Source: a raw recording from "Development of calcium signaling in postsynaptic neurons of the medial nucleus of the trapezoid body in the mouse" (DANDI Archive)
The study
The medial nucleus of the trapezoid body (MNTB) is an auditory brainstem relay of glycinergic neurons, each driven by a giant glutamatergic synapse, the calyx of Held. Calcium was imaged in slices from mice aged one day to three weeks, spanning hearing onset at about day 12, with receptor agonists or electrical stimulus trains given, to ask how receptor-driven calcium signalling changes with age.

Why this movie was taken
It is one of many recordings, not chosen for what it shows, and may be uneventful. A postnatal day 7 mouse slice (sex not recorded) received DHPG, an agonist of group I metabotropic glutamate receptors; application time and dose are not stored. Widefield GCaMP fluorescence brightens as calcium rises. Left: fluorescence, fixed contrast, not bleach-corrected. Right: smoothed dF/F against the first 40 s, black -8.6%, dark grey no change, white +25.7%. Its rough bleaching correction uses fading up to the last 40 s, so slow or lasting changes are uncertain. Motion is uncorrected: paired light and dark edges suggest movement, slowly darkening cells may be bleaching, and horizontal bands or uniform shifts may be optical. 100 frames, about 6 s apart, 0 to 595.2 s; every second raw frame, pixels binned 4x4. Scale not recorded; the picture may be rotated or mirrored.

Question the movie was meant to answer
Does calcium-indicator fluorescence in the day 7 MNTB change during a recording with DHPG application, and if so when, where and in which cells?

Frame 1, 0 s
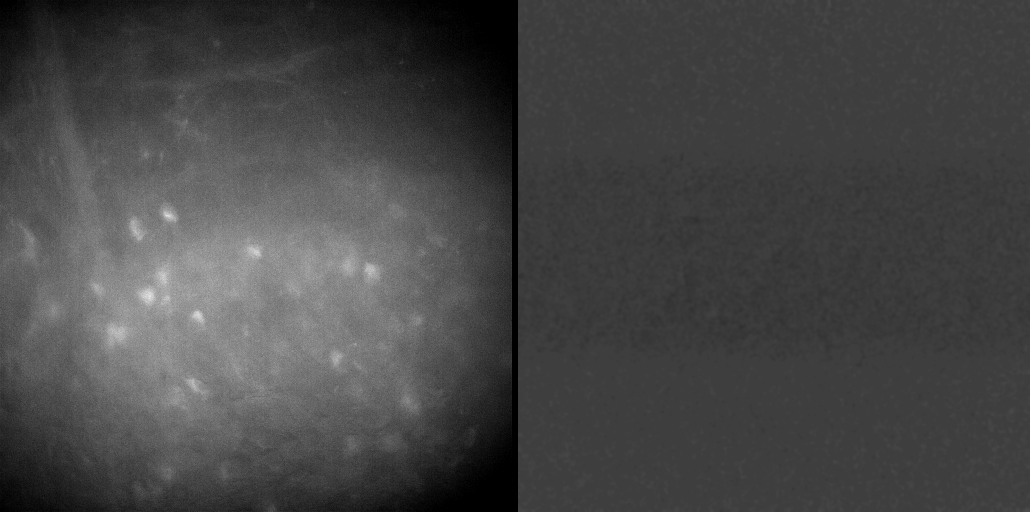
The slice holds day 7 MNTB neurons at rest, about five days before hearing begins. In other work, each principal neuron at this age is already contacted by a young calyx of Held, whose glutamate drives it through fast AMPA and NMDA receptors; the neuron in turn sends glycinergic inhibition to other auditory nuclei. Glutamate can also reach group I metabotropic receptors (mGluR1 and mGluR5), which DHPG activates directly. These couple through Gq and phospholipase C to IP3, which releases calcium from the endoplasmic reticulum, and store-operated or TRP-type channels may add entry from outside. The experiment asks whether this route raises calcium in the cell bodies, and in which ones.

About a dozen compact somata stand out from a diffuse glow that probably combines neuropil with out-of-focus cells, while a pale strand along one side may be a fibre bundle or vessel. The brightest cells may express more GCaMP, hold higher resting calcium or be unhealthy; brightness alone cannot separate these, nor identify every cell as a principal neuron. No soma departs from baseline in the dF/F map, whose faint broad band crosses cells and neuropil alike and is probably optical. No drug response is visible yet.

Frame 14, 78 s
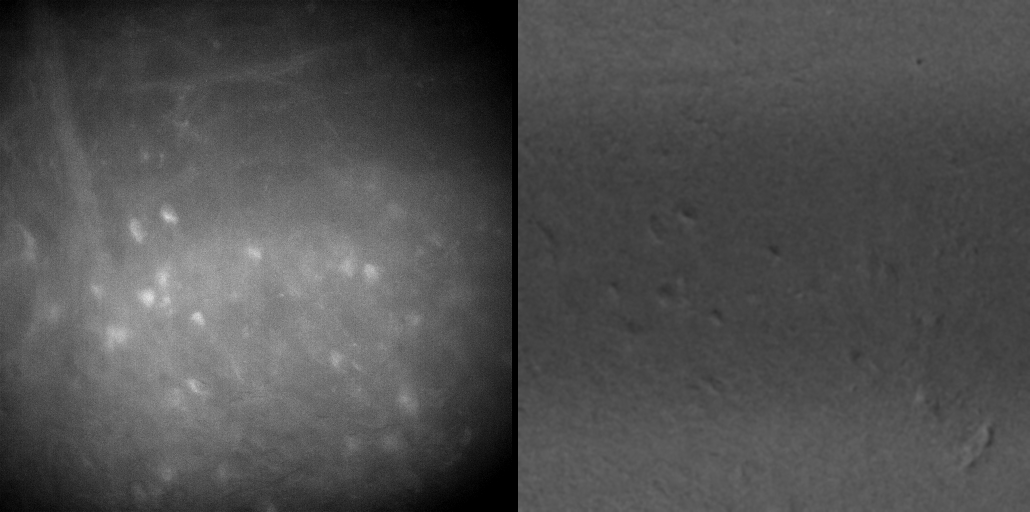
The MNTB neurons still show no convincing calcium response to DHPG; what changes is the position of the tissue. The somata hold steady through about 36 s, then from roughly 54 s the brighter ones acquire a dark edge paired with a lighter one in the dF/F map, all offset in much the same direction and growing stronger to 78 s. Gq-driven store release would be expected to lift whole cell bodies, so a slice drifting slightly fits better. Some thin processes between the somata look crisper by 78 s, suggesting that focus has shifted too. Settling, bath flow or swelling could cause this; nothing here dates the drug's arrival.

At 48, 60 and 78 s the dF/F jumps by about 3% in broad bands on both sides of the cell-rich middle, and it falls back to baseline in the frames between. Calcium in neuropil would not switch on and off like this while crossing tissue types alike, so the bands are probably optical. A pale spot beside one soma near the lower edge of the cell group is worth following, but movement could explain it.

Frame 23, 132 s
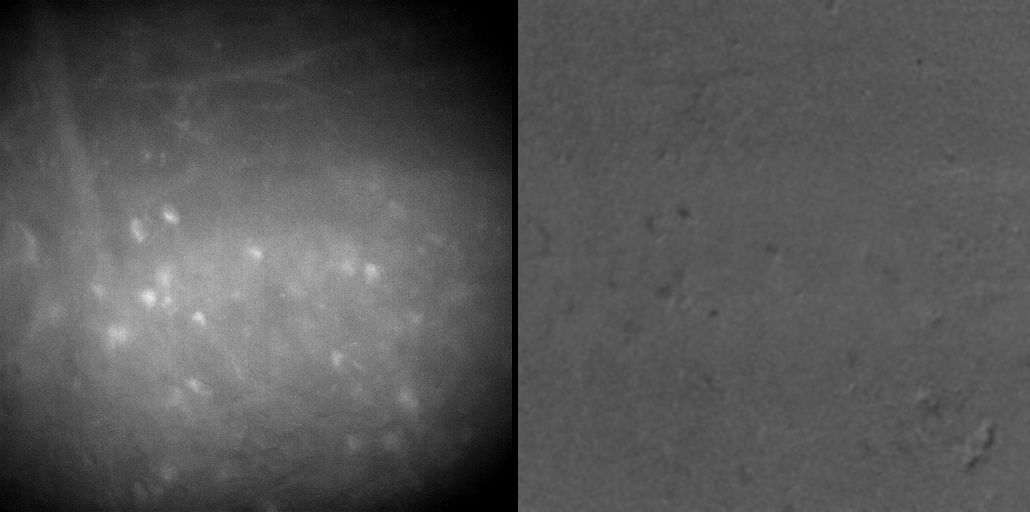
The MNTB neurons still give no convincing calcium response to DHPG through 132 s. If Gq signalling were emptying their stores, whole somata should brighten against their surroundings. Instead the brighter ones keep their dark edges, and by 120 to 132 s several are mostly dark spots with weaker pale partners. A tissue still displaced from its starting position, with a slight change of focus, explains this best, and the pale strand beside the cell group also looks softer; bleaching of the brightest cells may add to it. The drug may not have arrived yet, so this says nothing about whether the cells have working mGluR1 or mGluR5.

The broad bands vanish by 84 s, return at 102 and 108 s and are gone again by 114 s, which strengthens the optical reading over a neuropil wave. The lift at 132 s is different: it is about 3% nearly everywhere, including the cell-rich middle that the bands spare, so it is something new, though no soma stands out in it. The pale spot near the lower cells stays in place beside a dark patch without growing, so it probably reflects displacement rather than a calcium rise.

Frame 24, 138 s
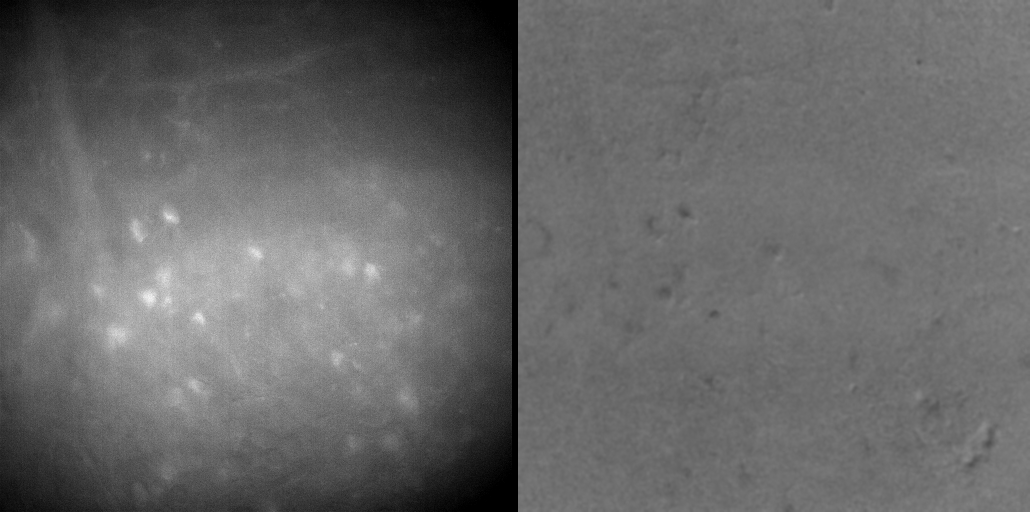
The MNTB neurons still show no calcium response of their own to DHPG. Between 132 and 138 s the dF/F lifts by a further 3% almost evenly across the somata, the neuropil, the pale strand and the dim tissue outside the cell group, continuing the lift noted at 132 s. Store release through mGluR1 or mGluR5 should differ between cells with different receptors, stores and indicator levels, and should make responding somata stand out. Instead the brightest neurons keep their dark spots and pale partners, rising only with the field, so the tissue still appears displaced from its starting position.

This is a steady climb from frame to frame, unlike the earlier bands that came and went. It adds light evenly without raising the brightest somata further above their surroundings. Stronger excitation would have increased that difference, so a veil of extra light, such as a faintly fluorescent solution entering the bath or stray light, is the likelier cause. A diffuse neuropil rise, blurred by out-of-focus light, cannot be excluded, but it should be stronger within the nucleus than beyond it, and no such difference is clear. Whether the drug has arrived remains unknown.

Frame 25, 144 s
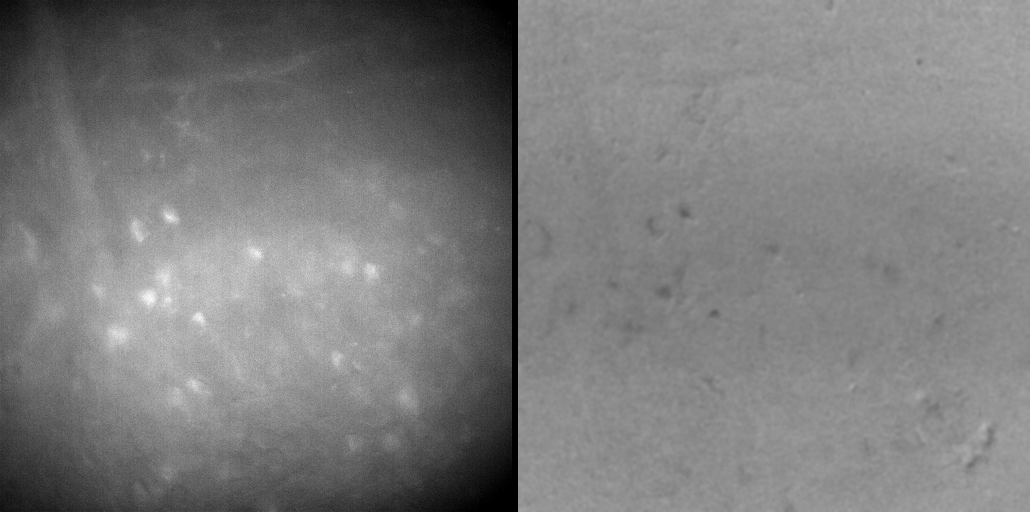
The MNTB neurons still show no calcium response of their own, and this interval weakens the idea of a diffuse neuropil rise. The dF/F climbs again by several percent within one 6 s step, but least across the band containing most of the somata and more in the tissue on either side of it, including dim regions outside the cell group. DHPG acting on mGluR1 or mGluR5 in these neurons or their dendrites should favour the nucleus instead. Two things probably overlap here: the even veil of added light, still building, and another of the brief bands that spare the middle of the field.

The brighter somata stay darker than their surroundings. The central neuron has lost much of its pale partner, and one of the pair toward the far side has darkened further. This need not mean falling calcium: the same light added to a bright cell is a smaller fraction of its starting signal, so bright somata look dark in dF/F under a veil. Displacement, slight defocus and bleaching may contribute. A small receptor-driven rise could be hidden beneath these shifts.

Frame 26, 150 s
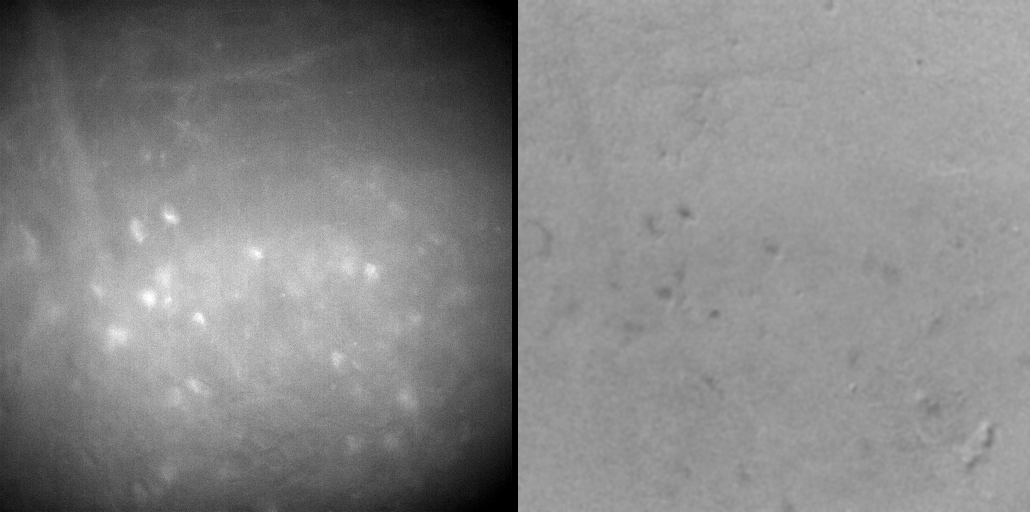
The MNTB neurons still show no calcium response of their own. The cell-rich middle of the tissue, which lagged at 144 s, has now caught up by a few percent, leaving the dF/F nearly even, at about 12%, across the nucleus and beyond. Seen alone, this could pass for DHPG raising calcium in MNTB dendrites and somata. However, the pale strand and areas outside the cell group have risen as much as the nucleus, while no soma rises above the neuropil beside it. The passing band has gone and the even veil of added light remains, now built up steadily over about 20 s. Something fluorescent spreading through the bath, or stray light, explains this better than calcium, though a weak, diffuse receptor-driven rise could be hidden within it.

The brighter somata keep their dark spots in the same places. The central neuron again has a faint pale partner beside its dark spot, so its weakening at 144 s was probably a small fluctuation in position or focus rather than steady drift.

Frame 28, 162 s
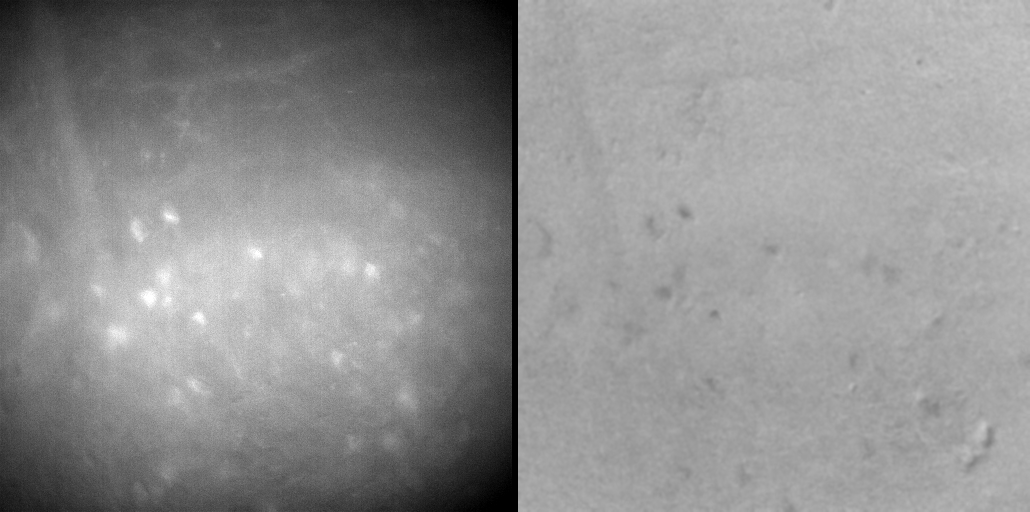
The MNTB neurons may be giving the first hint of a calcium rise, but it is too weak to call a response to DHPG. At 162 s two faint, rounded, roughly soma-sized pale patches appear on the far side of the nucleus, one between the central neuron and the dark pair, the other beyond that pair. Unlike the displaced bright cells, neither has an obvious dark partner. Neurons with low resting GCaMP signal could look like this if mGluR1 or mGluR5 began releasing stored calcium, but flicker or a slight focus change could too. A real rise should strengthen and stay with the same cells.

The veil of added light gains only another 2% or so since 150 s, inside and outside the cell group alike, so its climb is slowing. The patches appear about 30 s after it began. If the veil marks new solution reaching the bath, which is a guess, that delay would suit a drug diffusing into the slice. The brighter somata keep their dark spots with little change, giving no sign of a response.

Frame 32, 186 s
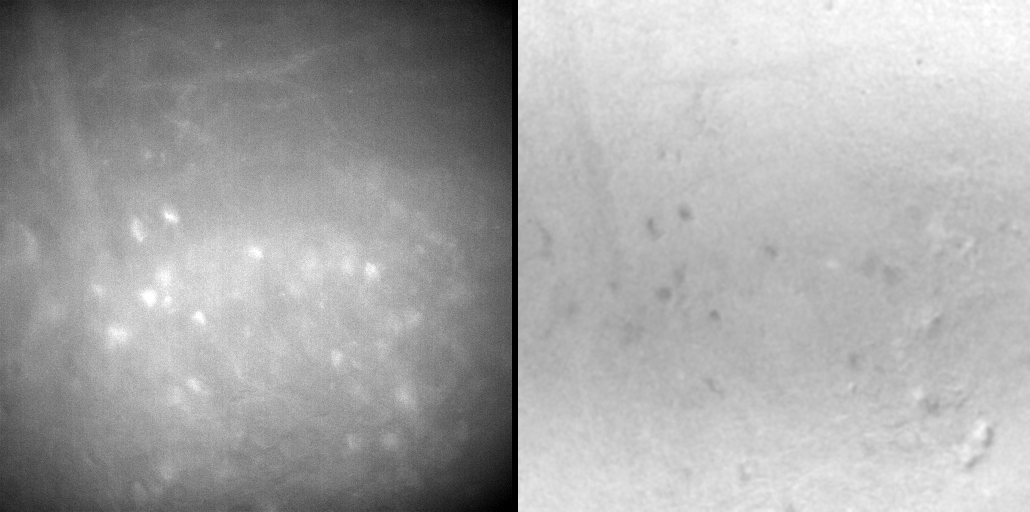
A few MNTB neurons may now be starting a slow calcium rise, strengthening the hint at 162 s. The rounded pale patch between the central neuron and the dark pair stays in place and gains contrast step by step to 186 s, without a clear dark partner. More pale, roughly soma-sized patches emerge beyond the pair, toward the far edge of the nucleus, mainly from 174 s. Gradual DHPG wash-in, with mGluR1 or mGluR5 releasing stored calcium, could recruit dim resting neurons this way. However, several far-edge patches lie among light-dark relief and their cells look crisper in the fluorescence, so local movement or refocusing remains a strong alternative there; the isolated patch is the better candidate.

The brighter somata keep their dark spots and show no rise. The large lift at 186 s arrives in one step, strongest in tissue on both sides of the cell-rich middle, so it fits the earlier optical bands rather than drug-driven calcium.

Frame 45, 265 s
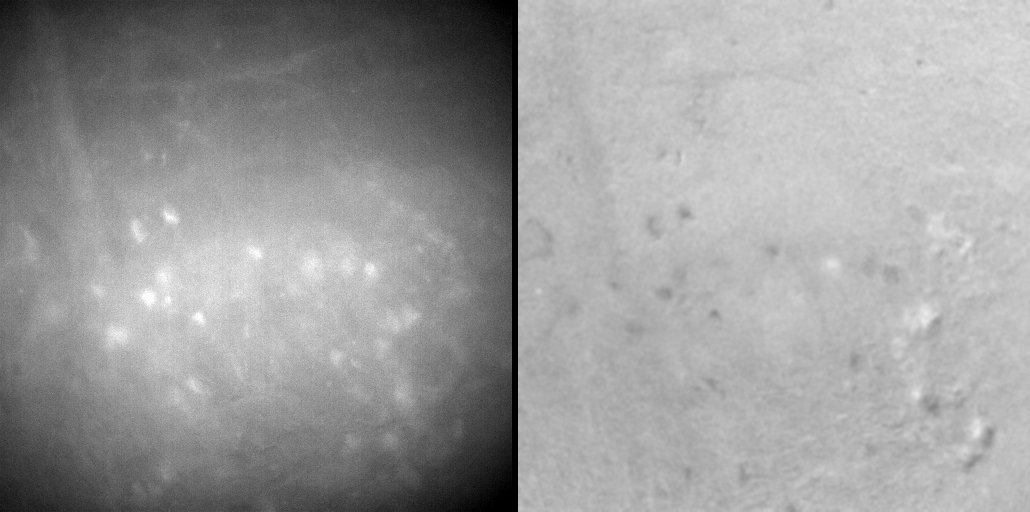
A small group of neurons on the far side of the MNTB may now be holding raised calcium. The isolated patch between the central neuron and the dark pair brightens gradually, gaining most of its signal by about 240 s and creeping a little higher to 265 s; it keeps its place without a dark partner, and its soma also looks brighter in the fluorescence. The soma has about doubled its brightness above its surroundings without its outline becoming narrower, which fits a calcium rise somewhat better than a cell coming into focus. Several far-edge patches strengthen over the same period. If DHPG is responsible, slow wash-in could recruit mGluR1 or mGluR5, with store release followed by calcium entry sustaining the plateau. However, the far-edge tissue is sliding slightly inward, leaving dark edges beside the patches, so the isolated soma remains the best candidate.

The bright somata stay dark in dF/F, so any response is selective or masked by displacement, bleaching and the added light. That light has levelled off at about 17% since 200 s, inside and beyond the nucleus, while the brief bands still come and go on top of it, at 204, 234 and 259 s. A very faint, diffuse lift beside the isolated soma could be neuropil calcium or out-of-focus light.

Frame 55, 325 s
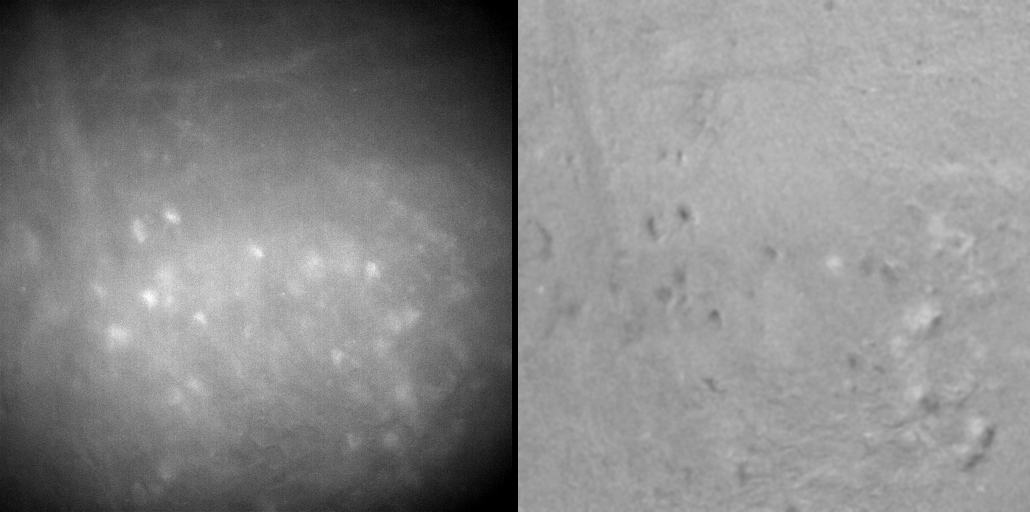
No new MNTB neurons join the candidate response to DHPG, and the isolated soma between the central neuron and the dark pair neither climbs much further nor returns to baseline. It stays paler than the neuropil beside it through 325 s, though its contrast looks slightly softer at the end. Sustained mGluR1 or mGluR5 signalling could hold such a plateau through calcium entry after store release, but a cell left in a new focal plane would also stay bright, so persistence alone does not decide it.

Tissue movement gains weight: from about 307 s, light partners reappear beside the central neuron, the dark pair and several bright somata on the opposite side, while those somata look less crisp in the fluorescence. The far-edge patches hold their pattern of light and dark edges, so they remain weak evidence for calcium. The main field-wide event is that the veil of added light, level at about 16 to 17% for roughly two minutes, starts to fall, losing about 4% between 319 and 325 s. Tissue outside the nucleus falls as well, while the isolated soma stays above its surroundings. This fits fluorescent solution or stray light leaving the field better than calcium clearance.

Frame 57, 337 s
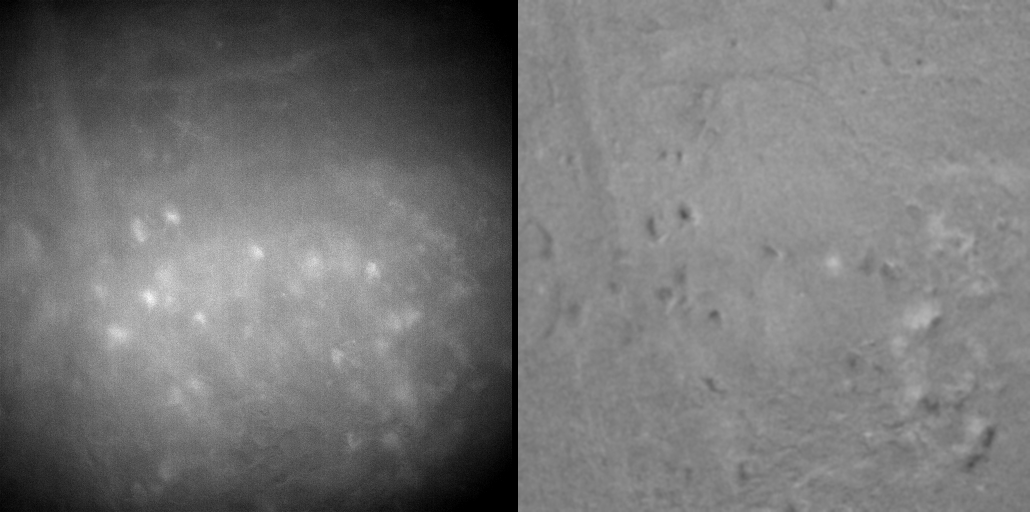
The MNTB neurons add no new calcium response between 325 and 337 s. The isolated soma still stands above its surroundings by about the same margin while the veil of added light goes on thinning, from about 13% to 10%, with a brief band on both sides of the cell-rich middle at 331 s. Its signal is therefore local to that cell or focal plane and separate from the veil, and the slight softening noted at 325 s has not become a decline. A calcium plateau maintained by mGluR1 or mGluR5 would look like this, but so would a lasting focus change.

The far-edge patches keep their dark borders, and the brighter somata remain dark with small light partners, so displacement persists. The fall also spans the pale strand and tissue outside the nucleus, and the bright somata stand as far above their surroundings as before. Light is being removed evenly from the whole field, which is not what neurons clearing calcium would produce.

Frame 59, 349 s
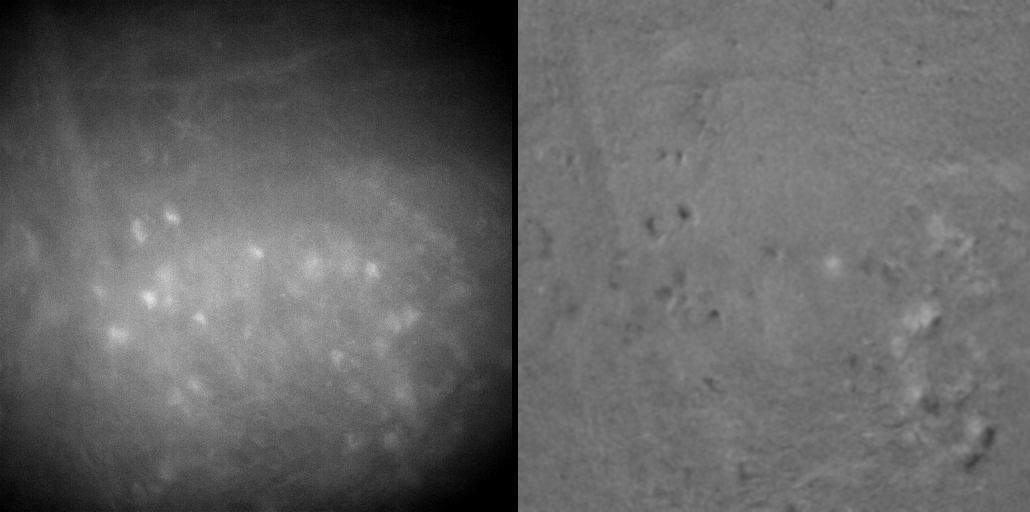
The MNTB neurons show no new calcium response between 337 and 349 s, and none of the candidate cells clearly recovers. The isolated soma stays above the neuropil around it by much the same margin, now more than 100 s after its steep rise ended near 240 s. In cultured cortical neurons, DHPG gives a first calcium peak from stores and then a lower, lasting signal that depends on store-operated entry (PMC5735122), so a sustained DHPG effect remains possible. A steady plateau without visible oscillation could also be a lasting focus change.

The far-edge patches also persist with their dark borders, and the bright somata show no rise. The veil of added light keeps falling, from about 10% to 7%, inside and outside the nucleus alike, with one more brief band at 343 s. Because the isolated soma holds its local contrast through this fall, the two signals have different sources, and the veil is probably not calcium.

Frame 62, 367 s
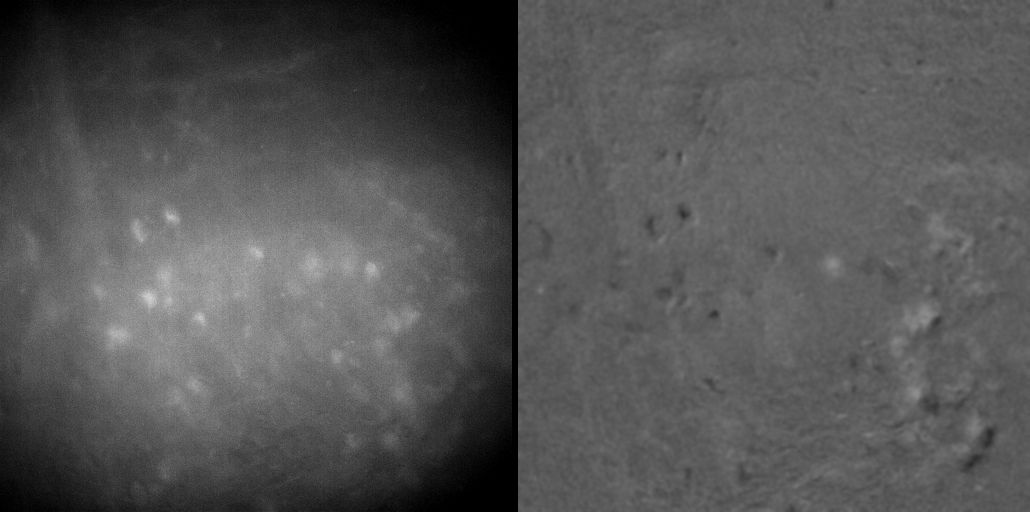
The MNTB neurons show no new calcium response between 349 and 367 s, and the isolated soma holds its signal. Its contrast against the neuropil is as high as at any time in the recording, at roughly 2.7% dF/F, so there is no sign yet of calcium being pumped out or returned to stores. If DHPG is acting here, mGluR1 or mGluR5 signalling is probably still sustaining calcium in this cell. The soma's soft, rounded outline in both views also suits a neuron lying somewhat out of focus, so a lasting focal shift remains possible.

The far-edge patches and their dark borders stay fixed, and the bright somata remain dark with the same light partners, suggesting that the slice is displaced but now nearly still. The veil of added light is almost gone, down to about 4% by 367 s across tissue within and beyond the nucleus, with a brief band at 361 s. The plateau in the isolated soma has therefore outlasted most of it. If the veil came from the perfused solution, the agonist may now be washing out, but nothing in the frames identifies it.

